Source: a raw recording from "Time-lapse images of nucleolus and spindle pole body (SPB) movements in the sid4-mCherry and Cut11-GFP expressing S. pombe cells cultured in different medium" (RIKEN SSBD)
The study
Live Schizosaccharomyces pombe grown in five media (YEA with 3% glucose; YEA with 0.04% glucose; YEA with 3% glucose and NH4Cl; EMM; EMMG) were filmed to study how nutrients affect movements in the nucleus. Each medium was imaged on a single day.

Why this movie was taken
It is one of several fields in YEA with 3% glucose, taken here as the reference medium. It was not chosen for any event. Green is Cut11-GFP, marking the nuclear envelope. Magenta, taken about 5 s after green, is uncertain: the archive lists Sid4-mCherry (spindle pole body), but the dataset is named 'nucleolus' and the labelled body is about 1 µm wide, so it is probably nucleolar. Overlap is white; cell bodies are only faint background. Single panel, 512 x 512 px, 0.16 µm per pixel; 61 frames, 30 s apart, 0 to 30 min. Nineteen black frames are missing files, not events. Each frame is a maximum projection of 41 planes 0.2 µm apart, lightly smoothed, so depth is lost and envelopes may look like mottled discs. Contrast is fixed; bleaching and drift are uncorrected. No stimulus is recorded; temperature and time in medium are unknown.

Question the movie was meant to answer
How, if at all, do the nuclear envelope and the red-marked body change in position and shape over 30 min in this medium?

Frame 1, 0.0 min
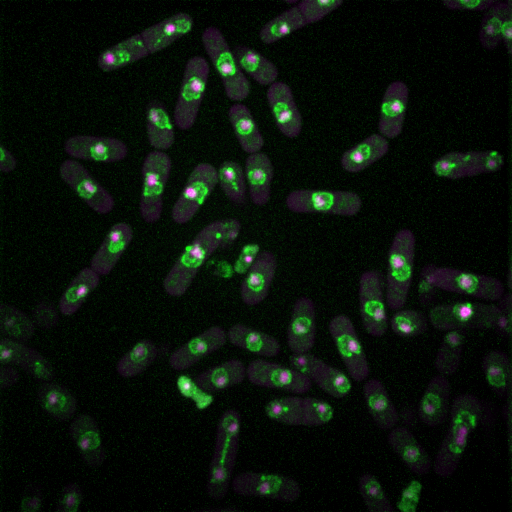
Each fission yeast cell is a rod that grows at its tips and keeps a single nucleus near mid-cell, where, from other work, microtubule bundles anchored to the envelope push against the cell ends. Cut11 is a membrane nucleoporin, so its GFP outlines the envelope through the pores; in mitosis it also helps seat the spindle pole bodies. The second marker fills one broad, off-centre body per nucleus, often against the envelope. That suits a nucleolus, where ribosomes are made, better than a compact spindle pole body, though its identity stays open. The experiment asks how much envelope and body move and deform during rapid growth on rich, high-glucose medium.

The population is unsynchronised and mostly in interphase: most rods hold one roughly round nucleus, several with small envelope bumps or adjoining puncta. One cell is in late anaphase, its two daughter nuclei joined by a thin Cut11-lined bridge, as expected of closed mitosis, and each already holds a marked body. A second, at lower right, is entering anaphase: its envelope is elongated around a drawn-out body. Some rods already hold two nuclei. In the upper-left pair and the pair below centre a dark line, probably the septum, already crosses the cell, so mitosis is over; the right-hand pair shows no clear septum and has a punctum between its nuclei, perhaps a bridge remnant from a division just finished. A few small cells with intense, diffuse Cut11 have lost a clear nuclear outline and are probably dying or dead.

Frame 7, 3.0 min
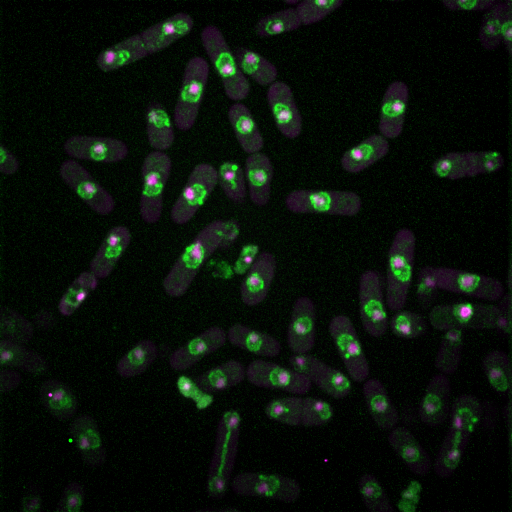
Two closed mitoses progress while interphase nuclei mostly hold station. In the late-anaphase cell, the daughter nuclei separate from roughly 8 to 10.5 µm, about 0.8 µm/min, in the range known for fission yeast anaphase B. A spindle inside the Cut11-lined bridge is probably elongating and pushing them apart; the spindle itself is unlabelled.

In the lower-right division the stretched body splits by 1 min, and by 3 min its two halves sit about 5 µm apart, each in its own nucleus, with a Cut11 bridge between them. A body drawn out and then split is expected of a nucleolus following the segregating rDNA, and argues against a compact spindle pole body.

In the right-hand binucleate cell, the punctum between the daughters fades into the background by about 2 to 3 min, consistent with clearance of bridge membrane. In the septated upper-left pair several puncta persist on both sides of the septum, so they may be pore-bearing membrane of another kind and not fresh bridge remnants. Interphase envelopes change their bumps and outlines slightly, while their bodies mostly keep the same side of the nucleus.

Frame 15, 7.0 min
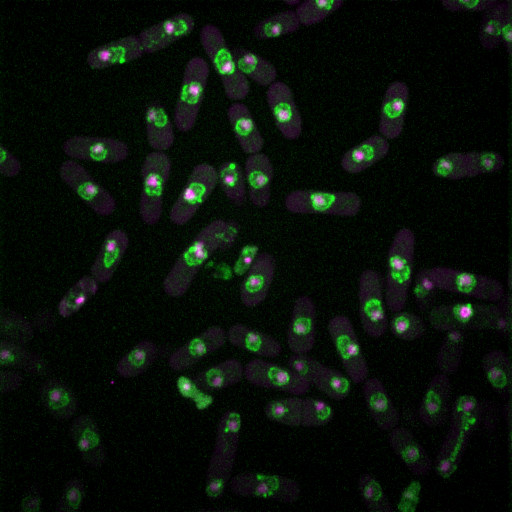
The late-anaphase cell has finished separating its nuclei. Its Cut11-lined bridge held until about 5.5 min, broke in the middle by 6 min and was mostly gone by 7 min, leaving small remnants. The marked bodies reached about 11 µm apart and fell to about 10 µm by 6.5 min, a small recoil consistent with loss of spindle push. In other work, pores are lost from the bridge middle, the envelope opens locally, and spindle disassembly follows with a sudden movement of the daughters toward each other (PMC11148042); that order fits what is seen here, though pore loss alone would also erase Cut11.

The lower-right division is still in anaphase: its nuclei, each with a body, move from about 5 to just over 10 µm apart, about 1.3 µm/min, joined by a beaded bridge.

The binucleate pair at upper left kinks at its septum between 4 and 4.5 min, and by 5.5 min has lengthened from about 17 to 18.3 µm, with a notched junction. Septum digestion has probably let turgor bulge the new ends.

Interphase bodies mostly keep their side. One small cell briefly extends, then retracts, an envelope protrusion opposite its body, possibly through microtubule force.

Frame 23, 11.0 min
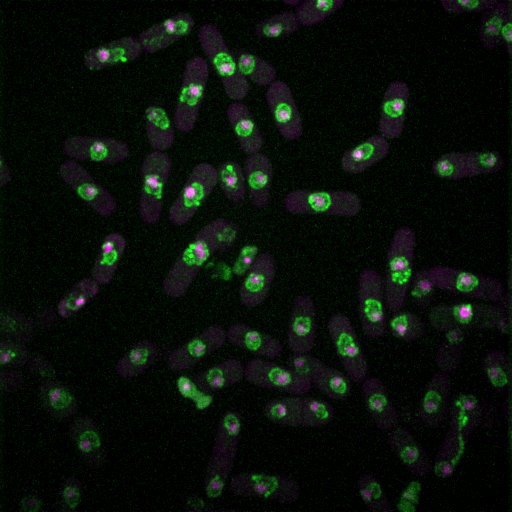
The first division moves on from mitosis to cytokinesis. Its daughters ease only from about 10 to 9.6 µm apart, so the recoil after bridge loss has not become a large return, and by about 11 min a faint dark line that excludes the marker's cell background crosses mid-cell, probably the growing septum. Each daughter retains its marked body.

The lower-right division has nearly stopped separating its nuclei, yet they remain connected. The bodies sit about 11 µm apart, up from just over 10 µm, well below the earlier rate. The beaded Cut11 bridge persists and bows sideways by up to about 1.5 µm, most clearly at 8.5 to 10 min. The spindle inside it may be bending under load, or the membrane may have gone slack.

Interphase nuclei deform locally more than they travel. In the horizontal cell near the centre, a pointed envelope rounds up by 11 min, while in the cell at mid-left the elongated envelope becomes compact beneath a body that still caps the same end. Shifting microtubule forces could do both, though nuclear rotation within the projection could contribute. Several bodies stay eccentric while the envelope beside them changes, suggesting they hold a stable position within the nucleus.

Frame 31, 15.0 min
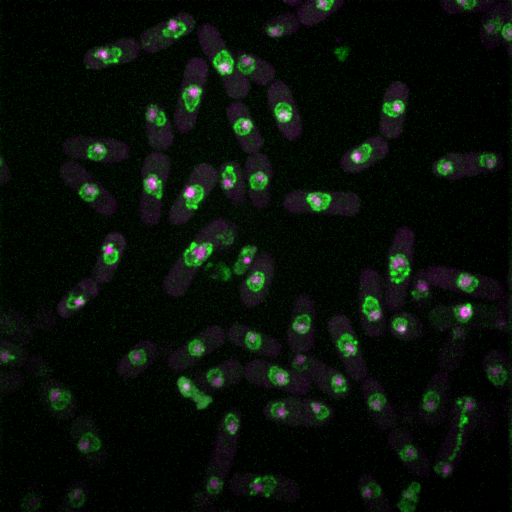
Anaphase separation has stalled in the lower-right division without its Cut11 bridge being lost. The daughter nuclei still sit about 11 µm apart, yet the bridge that bowed earlier has straightened to within about 0.6 µm by 14.5 min and remains beaded. Straightening without further separation fits a slack or bent bridge becoming taut, perhaps as membrane is drawn back or the spindle changes; rotation in depth could also straighten the projection. The earlier division keeps its daughters about 9.5 µm apart while the line across its middle, probably the septum, darkens.

In two long cells, at centre-left and centre-right, Cut11 gathers into coarser, brighter puncta around the nucleus, so pores or pore-rich membrane are probably clustering there; rounder neighbours show no such change.

Interphase envelopes bend out and recover within minutes. One upper-centre nucleus extends a point opposite its body at 13 to 13.5 min and rounds up by 14.5 min. The neighbouring lobed nucleus becomes a teardrop tapering away from its body, while the central horizontal nucleus turns angular again. Brief, local deformations suit microtubule pushing or pulling, though unlabelled. Bodies mostly hold their side, but the central one shifts toward one edge, so it may move or the nucleus may rotate.

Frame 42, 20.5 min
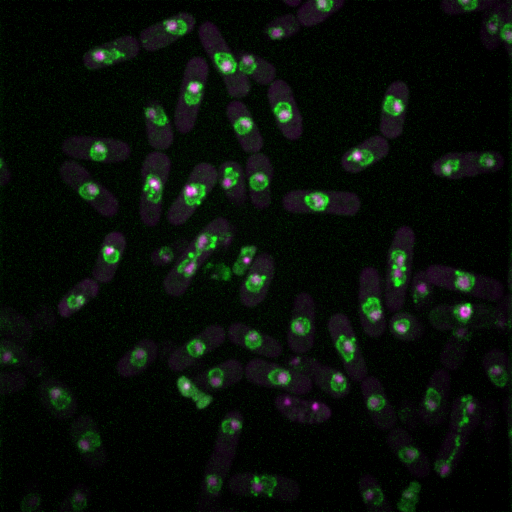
Two long cells have entered anaphase, each keeping its envelope. In the centre-left cell, the envelope and body lengthen together by 18 to 18.5 min; by 20.5 min two nuclei about 5 µm apart, each with a body, are joined by a narrow Cut11 neck. In the centre-right cell, the nucleus has pinched into an hourglass with a body in each lobe. An unlabelled internal spindle is probably driving both, and stretch-then-split again fits a nucleolus. Puncta bordering the centre-right nucleus may be clustered pores or pore-rich folds.

The lower-right bridge still spans daughters about 11 µm apart, thinner and gapped, although a dark line, probably the septum, has grown across the cell since about 15.5 min. Cytokinesis has thus gone ahead before the bridge was cleared, the reverse of the first division.

The septated pair below centre probably dies. Its envelopes become irregular by 17 min; by 18 min the pair has kinked and shortened from about 10.4 to 9.3 µm with patchy cytoplasm, and Cut11 is lost from both halves by 18.5 min. Cell background dims little, so sudden water loss is likelier than complete spilling, and acidification could quench GFP while sparing mCherry. Both halves failing across a visible septum suggests an incomplete seal or a common insult. Other interphase nuclei change shape but mostly hold position.

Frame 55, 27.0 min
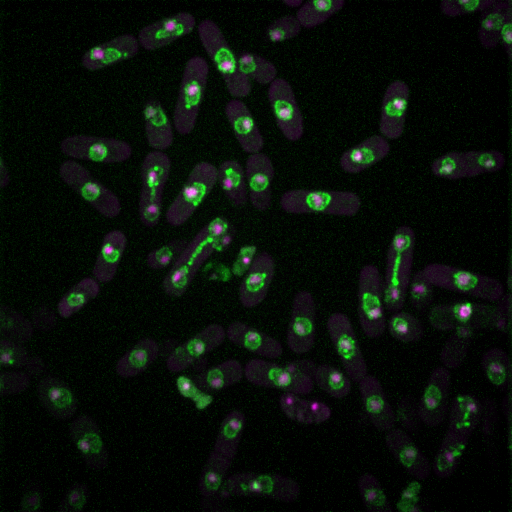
Three closed mitoses are now dividing, and each keeps Cut11-lined membrane between its daughters. In the centre-left cell, the bodies separate from about 5 to 10 µm; in the centre-right cell, from about 2 to 8 µm, mostly after 22.5 min. As they part, puncta near their necks give way to long, beaded bridges, so pore-rich surplus membrane may be drawn into them while an unlabelled spindle elongates; in nem1 mutants, clustered pores and excess membrane do enter the anaphase bridge (PMC8967992). Some puncta beside the upper centre-left daughter stay behind with a dim nucleus that has lain there from the start, so they probably belong to an overlapping cell.

A third cell, at left, stretches its body into a column by 24 min; by 27 min the column has split into two bodies about 5.5 µm apart, one per nucleus, with only Cut11 membrane between them.

The lower-right bridge breaks between 22.5 and 24 min, at the level of the septum. Its remnants retract, and the bodies draw together from 11 to 9.5 µm by 24 min and 8.7 µm by 27 min, almost entirely by movement of the lower daughter. Loss of spindle support could do this; the septum may also have severed the bridge. Most interphase nuclei hold station.

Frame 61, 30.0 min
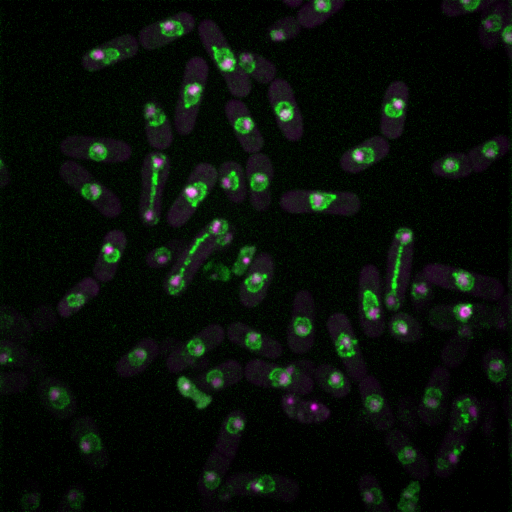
All three closed mitoses are still elongating as the movie ends. In the left cell, the bodies move from about 5.5 to 8.5 µm apart, roughly 1 µm/min, each already in its own daughter nucleus. The centre-right nuclei part from about 8 to 10.5 µm; the centre-left pair slows, from 10 to 11 µm, as its Cut11 bridge bows by nearly 1 µm. Its spindle may be bending near full length, as I suggested for the lower-right division, whose disconnected daughters creep closer still, to about 8 µm, on either side of the septum.

The binucleate pair at right hinges open from 28.5 min, one daughter swinging outward; its nucleus is in the new place by 29.5 min. At 28.5 min a single marker stack catches the outer end in both its old and new places, so the swing probably takes only seconds. Turgor probably snaps the new ends apart once one side of the septum wall gives way. The pair that lost Cut11 has gone on shrinking, to about 8 µm.

Interphase envelopes still deform reversibly: an upper-left nucleus extends a Cut11-tipped tail, then largely retracts it, while the central horizontal one grows a point away from its body. Interphase bodies end a median of only 0.6 µm from where they began. So, over 30 min, large displacements come mainly from mitosis and cell separation; interphase nuclei mostly change shape, with bodies staying eccentric.

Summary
Fission yeast keeps its nuclear envelope through most of mitosis: an internal spindle, unlabelled here, probably lengthens the envelope until two nuclei remain joined by a Cut11-lined bridge. In interphase, known microtubule pushing centres the nucleus. At 0 min most cells were in interphase and one was in late anaphase; its bodies separated to about 11 µm, its bridge broke by 6 min, the daughters recoiled by about 1 µm, and a dark line, probably the septum, followed by about 11 min. A second division, at lower right, split its marked body by 1 min and stalled near 11 µm; its septum appeared by about 15.5 min, yet its bridge lasted until 22.5–24 min. Three more cells entered anaphase late, two by 20.5 min and one by 27 min, and were still elongating at 30 min, with bodies about 8.5–11 µm apart. Interphase envelopes repeatedly bulged, pointed and recovered. One septated pair collapsed by 18 min and lost Cut11 by 18.5 min, probably dying. Two septated or binucleate pairs hinged open, at 4–4.5 and 28.5–29.5 min, probably completing cell separation.

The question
Partly answered. Interphase nuclei mostly stay near their starting place: 42 tracked bodies ended a median of 0.6 µm away, while envelopes deformed within minutes (13–14.5 min; the central horizontal cell at 0, 15 and 30 min). Bodies mostly stay eccentric on the same side, with occasional shifts that could be nuclear rotation. Large changes come from mitosis: envelope and body stretch and divide together (0–3, 18–20.5 and 24–27 min). This behaviour supports a nucleolus over a spindle pole body but does not prove it. Projection and the 5 s marker offset limit measurement of small or fast movements; field drift was small, under 0.3 µm. One field cannot show any effect of medium.

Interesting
1. In the lower-right division the bridge outlasted the stall by more than 10 min and still crossed the cell after the septum appeared. In the first division the bridge went first. In two divisions from other fields in this medium the bridge broke about 9 and 14 min after the body split; here it took about 22. Cytokinesis ran on time, so clearance of the bridge was probably what lagged, and the septum may finally have cut it. I am sure of the persistence and order, not the cause. Imaging tubulin, a nuclear-import reporter and a septum marker across many divisions would test this.

2. Several interphase envelopes extend points away from the marked body. The body may stiffen its side, or the spindle pole body may transmit microtubule force elsewhere. Confidence is low: the bias is weak across nuclei, the central horizontal nucleus points toward opposite cell ends at 21 and 30 min, and pores are about 20% sparser over the nucleolus (PMC8967992), so Cut11 may underreport bulges there. A pore-independent envelope marker with confirmed nucleolar, Sid4 and tubulin markers, with and without MBC, would test it.

3. Both halves of the septated pair collapsed together, then lost Cut11 within 30 s, while their marked bodies and faint cell background persisted. The order is clear, but the cause is not: water loss, acidification quenching GFP, or lysis remain possible, and the visible septum may have been unsealed. A permeability dye, a pH sensor and a septum marker would separate these.

